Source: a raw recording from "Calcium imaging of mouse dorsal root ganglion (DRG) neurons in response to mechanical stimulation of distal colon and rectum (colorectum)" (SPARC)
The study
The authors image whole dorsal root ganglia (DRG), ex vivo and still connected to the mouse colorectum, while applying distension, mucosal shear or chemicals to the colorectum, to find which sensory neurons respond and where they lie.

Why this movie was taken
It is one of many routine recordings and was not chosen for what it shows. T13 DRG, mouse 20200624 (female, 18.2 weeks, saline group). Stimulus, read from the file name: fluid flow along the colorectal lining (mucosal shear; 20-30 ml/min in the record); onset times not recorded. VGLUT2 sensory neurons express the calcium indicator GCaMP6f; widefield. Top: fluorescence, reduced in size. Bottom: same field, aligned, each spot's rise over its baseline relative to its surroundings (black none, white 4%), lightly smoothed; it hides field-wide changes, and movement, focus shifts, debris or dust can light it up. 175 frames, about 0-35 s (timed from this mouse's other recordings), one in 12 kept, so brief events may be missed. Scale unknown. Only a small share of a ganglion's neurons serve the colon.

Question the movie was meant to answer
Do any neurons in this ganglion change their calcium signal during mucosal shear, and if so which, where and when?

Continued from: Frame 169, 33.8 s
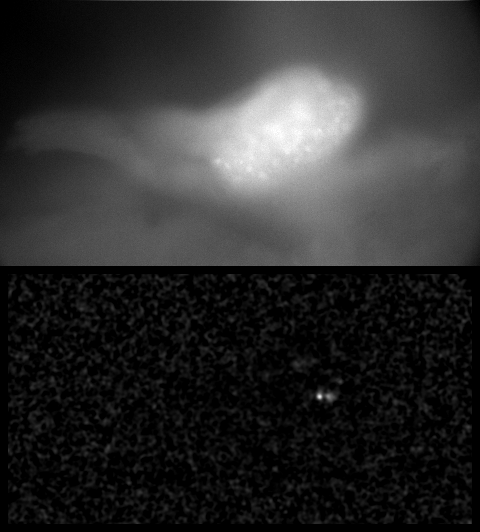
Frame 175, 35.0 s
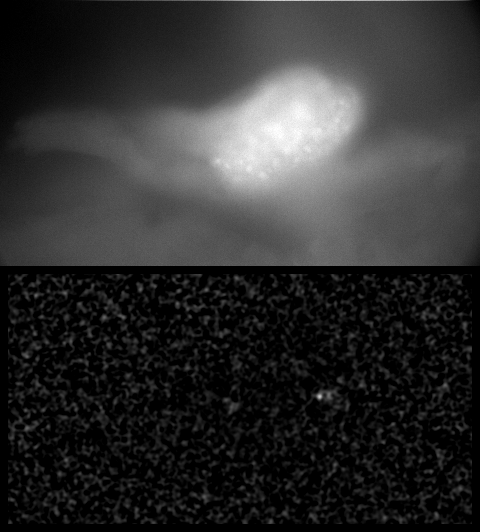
The adjoining pair keeps its raised calcium to the end of the recording, with no clear sign that other neurons have joined it. The stronger soma's GCaMP signal stays above 3.5% and its neighbour's near 2% through 34.8 s, so calcium entry still appears to match removal by pumps and exchangers. Both look weaker at 35.0 s, the neighbour more so, but the flicker also grows outside the tissue in that frame, so I would not read this as firing that has stopped.

The fourth soma has returned to rest by about 34.4 s, while the soft patch toward the ganglion's end is still near 1%. Another soft patch, below 1%, appears at the end facing the nerve or root from 34.2 s, about one cell's width from the site raised earlier. It could be a deep neuron taking up a little calcium, or a slight shift at that edge.

Over 35 s, several neurons probably changed their calcium, at different times and often more than once. The pair gives the strongest signal, and the midway marginal cell gave the most spike-like one. Without flow timing neither can be assigned to shear, and spontaneous firing or, for the plateau, a slow focus change remains possible.

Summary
T13 sensory neurons carry signals from the periphery to the spinal cord. When spikes invade a soma, calcium enters and GCaMP6f brightens; pumps and exchangers then clear it. Most of the ganglion stayed quiet, with small, largely unsynchronised signals at about ten sites. A central soma was raised from 0.0 s; a marginal neuron and a third neuron joined it by 6.4 s, and all three faded by about 10–11 s. A fourth soma, toward the nerve or root, was raised from about 7 to 12 s and again from 20 to 34 s.

From 12 s one compact soma rose, reached nearly 3% at 17.7 s, sank to 1% by 22–23 s, climbed again and stayed at 3–3.9% from 28.4 s almost to the end. Its neighbour joined from 24.7 s, near 2%. A midway marginal cell rose to about 2% three times, around 17, 23 and 26–28 s. The first marginal neuron returned from 29.2 to 31.4 s, and a soft patch toward the ganglion's end held 0.6–1% from about 13.5 s on. Out-of-focus light dilutes each signal, so true calcium changes were probably larger, but movement or focus could explain the weakest.

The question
The movie answers this partly. Several neurons probably changed their calcium, mostly where somata are resolved. In a similar preparation single spikes usually lift GCaMP6f by more than 3% and clear within 1–2 s [PMC6513768]. The midway marginal cell comes closest: at 16.1–16.9 s it jumped to about 2%, then decayed over some 2 s. The compact soma, seen at 15.7, 23.9 and 35.0 s, is the strongest signal; it rose, fell and rose again in place, with no matching step in the ganglion's position or sharpness, but slowly and without separate transients. Its neighbour is less certain because light may spread from the brighter cell.

Shear as the cause cannot be decided. Flow onset is unknown, and several of the same sites, including the compact, central and fourth somata, also brighten in a distension recording of this field. Mucosal endings are rare in the colon's splanchnic supply and usually answer stroking with a brief burst [PMC6288476], unlike the long plateau. No ganglion-wide recruitment appears, although the display would hide it.

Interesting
The marginal cell and a patch next to the nerve or root rose together at 22–23 s and again at 26–28 s. A shared input, or a tug on the tissue, could do this; the whole ganglion dimmed for single frames at 26.4 and 27.0 s. My confidence is moderate for the timing, low for the cause. Record colon pressure and flow alongside, then block contractions.

The neighbour's site matches the third neuron's at 6.4 s, so one cell was probably active alone and later beside the compact soma. Gap-junction coupling through satellite glia is an unlikely reason: dye coupling was absent in 3-month mice and seen from 8 months [PMC9916822], and this mouse is about 4 months old. Light spread is likelier. Confocal imaging would test it.

Several cells came back after 8–20 s of rest. Intermittent spontaneous firing is my best guess. Longer recordings before flow, with retrograde label from the colon, would show whether these cells serve it.

